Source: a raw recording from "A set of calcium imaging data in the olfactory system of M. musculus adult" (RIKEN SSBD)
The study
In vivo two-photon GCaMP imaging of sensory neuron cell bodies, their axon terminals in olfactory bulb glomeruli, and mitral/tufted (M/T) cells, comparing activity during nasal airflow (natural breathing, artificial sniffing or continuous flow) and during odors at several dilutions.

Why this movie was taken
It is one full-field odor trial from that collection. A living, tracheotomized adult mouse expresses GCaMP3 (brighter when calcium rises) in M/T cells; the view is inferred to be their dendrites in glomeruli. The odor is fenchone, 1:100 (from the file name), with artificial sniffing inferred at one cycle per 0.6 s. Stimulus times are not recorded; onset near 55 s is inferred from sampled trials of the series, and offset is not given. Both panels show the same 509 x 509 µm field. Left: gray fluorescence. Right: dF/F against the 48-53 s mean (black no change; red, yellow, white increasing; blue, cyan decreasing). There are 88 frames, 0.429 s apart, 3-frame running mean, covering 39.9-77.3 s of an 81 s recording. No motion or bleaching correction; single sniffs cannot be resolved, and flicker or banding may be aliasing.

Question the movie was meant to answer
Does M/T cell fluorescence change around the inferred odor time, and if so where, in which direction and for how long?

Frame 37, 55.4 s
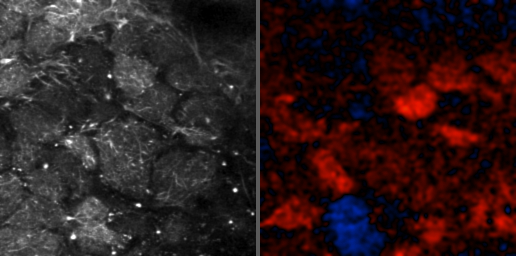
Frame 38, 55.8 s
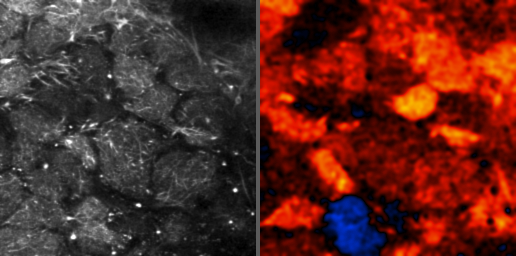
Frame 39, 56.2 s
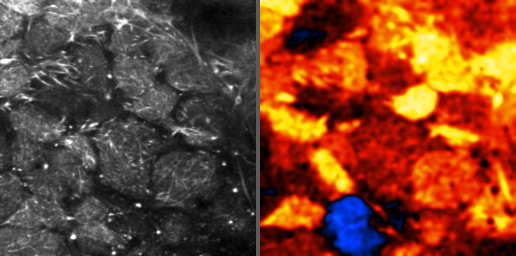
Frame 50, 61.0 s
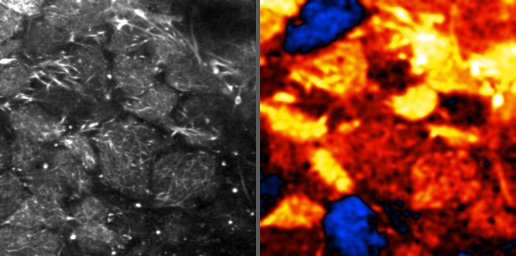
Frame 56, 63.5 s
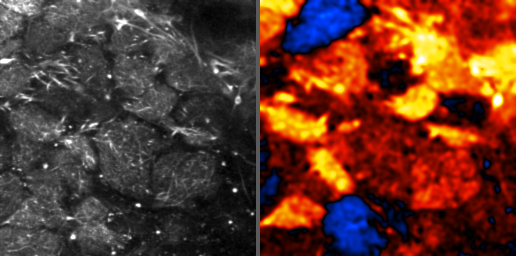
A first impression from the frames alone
Upper suppressed glomerulus behaves as if it has hidden excitation: brief mixed rise at onset, then a deeper fall at apparent odor offset before it recovers. Seen: this glomerulus is mixed or slightly raised at 55.8-56.2 s and wholly low by 58.0 s. It becomes clearly lower at 67.8-68.7 s, just as excited tufts collapse and the lower suppressed glomerulus recovers, then is near baseline by 70.0 s. The round and central glomeruli, weakly raised early, also drop below baseline around offset. Inference: all three may receive fast excitation plus slower, longer-lasting inhibition. Removing the excitation first would unmask the inhibition, so glomeruli would lie on a continuum of balance and the sign seen during odor would hide part of the input. Weak out-of-focus glow from excited tissue that vanishes at offset could imitate this. The deepening is clear; the mechanism is not.

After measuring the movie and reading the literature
Dimmed glomerulus dims further as odor ends
In one field of one mouse smelling fenchone, a patch of output-cell dendrites in the olfactory bulb dims about two seconds after the odor starts and dims a little more for about a second as it ends, clearly in two of three trials and marginally in the third, with stray light from bright neighbours making up an unknown part of it.

During fenchone most glomeruli in this field brighten, but two brightly resting ones dim. The upper one shows a brief rise, a delayed fall, then a deeper fall as the odor ends. This is in the pixels: +8%, then -23%, then -28%, near baseline by 70 s. The raw offset minimum lies below the plateau minimum in 3 of 3 trials, but only slightly in Fenchone_7. All come from one field of one animal.

First, what cannot be settled. Sensory input, GABA block and a deeper plane are absent, so cause is untested. Subtracting light measured in dark areas leaves most of the upper dip or almost none, depending on the area, and in Fenchone_7 reverses it with two of three areas. Stray light is therefore a serious rival.

I then measured contrast of fine dendritic texture, blind to smooth added light but not to in-focus neighbouring dendrites. It shows no upper onset rise in any trial, so the early flush is probably glow. The offset deepening is -0.087±0.018, -0.052±0.013 and -0.021±0.019; the lower glomerulus recovers at the same frames. Against sham windows the dip is clear in 2 of 3 trials and marginal in the third (-0.058 against -0.055).

The round and central glomeruli are firmer. Each rises early and undershoots at offset in 3 of 3 trials. Their minima barely move when glow is subtracted at any coefficient from 0 to 1.5. One caution: round texture is already below baseline late in the odor, and its texture drop only just exceeds shams in two trials. Excitation overlapping with slower suppression is the simplest reading for these two glomeruli.

The two dimmed glomeruli are not driven alike. The upper lags the lower by 2.5-2.7 s at onset raw, 1.9-2.3 s in texture, and recovers 1.0-1.7 s later. One shared slow process is not supported, since central recovers more slowly than upper and round.

The raw data are linearised from an 8-bit display with a 3-frame running mean. A simulated step shows that the mean creates no dip, though it blurs timing by about one frame. Drift and saturation are excluded; single-plane imaging admits glow.

The nearest paper opened, PMC8059884, reports suppressed and biphasic responses in M/T glomeruli and finds suppression usually accompanied by less glutamate. What is left as new is narrow: a brief further dip at offset in one suppressed glomerulus. The source paper was not reachable, and its figure may plot these trials. The deciding test is simultaneous imaging of sensory terminals and tufts, with and without GABA block.

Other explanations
1. Loss of out-of-focus glow explains the whole upper dip. For: glow loss is of similar size; subtraction removes most of the dip in main and reverses it in _7; no onset rise in texture. Against: texture deepens in 2 of 3 trials; the upper seam loses only 0.007, though it is contaminated by a process lighting up at offset; texture is blind only to smooth light, so in-focus neighbouring dendrites could still contribute. About 0.4 for the upper glomerulus, below 0.1 for the round and central undershoots.

2. The suppression is withdrawal of drive, not inhibition: sensory adaptation, after-suppression of airflow-driven input, or receptor-level inhibition by fenchone. For: PMC8059884 found suppressed M/T calcium nearly always accompanied by less glutamate; slow central recovery resembles recovery from adaptation. Against: nothing here, inputs were not imaged. About 0.4 as the source of suppression; compatible with the best explanation.

3. A separate brief event at offset (extra inhibition, or an airflow or valve change) rather than unmasking. For: upper, round and central reach minima together at 68.2-69.5 s, and some processes light up then. Against: the lower glomerulus simply recovers. About 0.25; not separable here.

4. Motion, focus or bleaching: drift at most 0.25 px, opposite signs in neighbouring glomeruli, 3 of 3 repeats. Below 0.03.

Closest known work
NEAREST: PMC8059884 (opened, passages). Same: M/T tufts of mouse glomeruli, with suppressed and some biphasic responses (glutamate: 7.2% suppressed, 3.5% biphasic). Differs: suppressed calcium usually followed reduced glutamate, with little evidence for feedforward or lateral inhibition; no offset deepening in the passages read. LEFT AS NEW: only the brief further dip of one already suppressed tuft glomerulus at odor offset, secure in 2 of 3 trials, and its lag of about 2 s behind another suppressed glomerulus.

- PMC11908152 (opened, passages). M/T glomeruli with mixed excitation and suppression, and a model with intra- and interglomerular inhibition. Differs: amplitude during odor; no offset unmasking in passages read.
- PMC3578271 (opened, passages). OFF and INHIBITED juxtaglomerular neurons; other cells, and OFF is a calcium rise.
- PMC6397952 (opened, passages). M/T spikes signal concentration decreases; not tufts.
- PMC7335155 (opened, passages). Antagonism in sensory neurons; cites Inagaki et al. 2020 on inhibition; bears on rival 2.
- PMC3610170 and PMC8127944, opened, passages. Diffuse or global signal in M/T imaging; bears on glow.
- PMC4219419 and PMC8275716 (opened, passages). Nothing matching.
- PMC5823956 (FISSA, abstract only). Out-of-focus contamination.

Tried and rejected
- Duplicate or spliced trials: rejected, frame noise correlation at most 0.05.
- Drift and saturation: rejected.
- Running mean: a simulated step smoothed by the 3-frame mean gives no dip, so smoothing alone did not produce it.
- Onset excitation inside the upper glomerulus: not supported at four filter scales, 3 of 3 trials.
- One shared slow kinetic: not supported. Two components carry 95% of variance, but with only four traces this is weak and shows no mechanism.
- Plain glow subtraction: inconclusive for upper in main and _8, against it in _7.
- Sham windows for the upper texture dip: passed clearly in 2 of 3, marginally in 1 of 3.

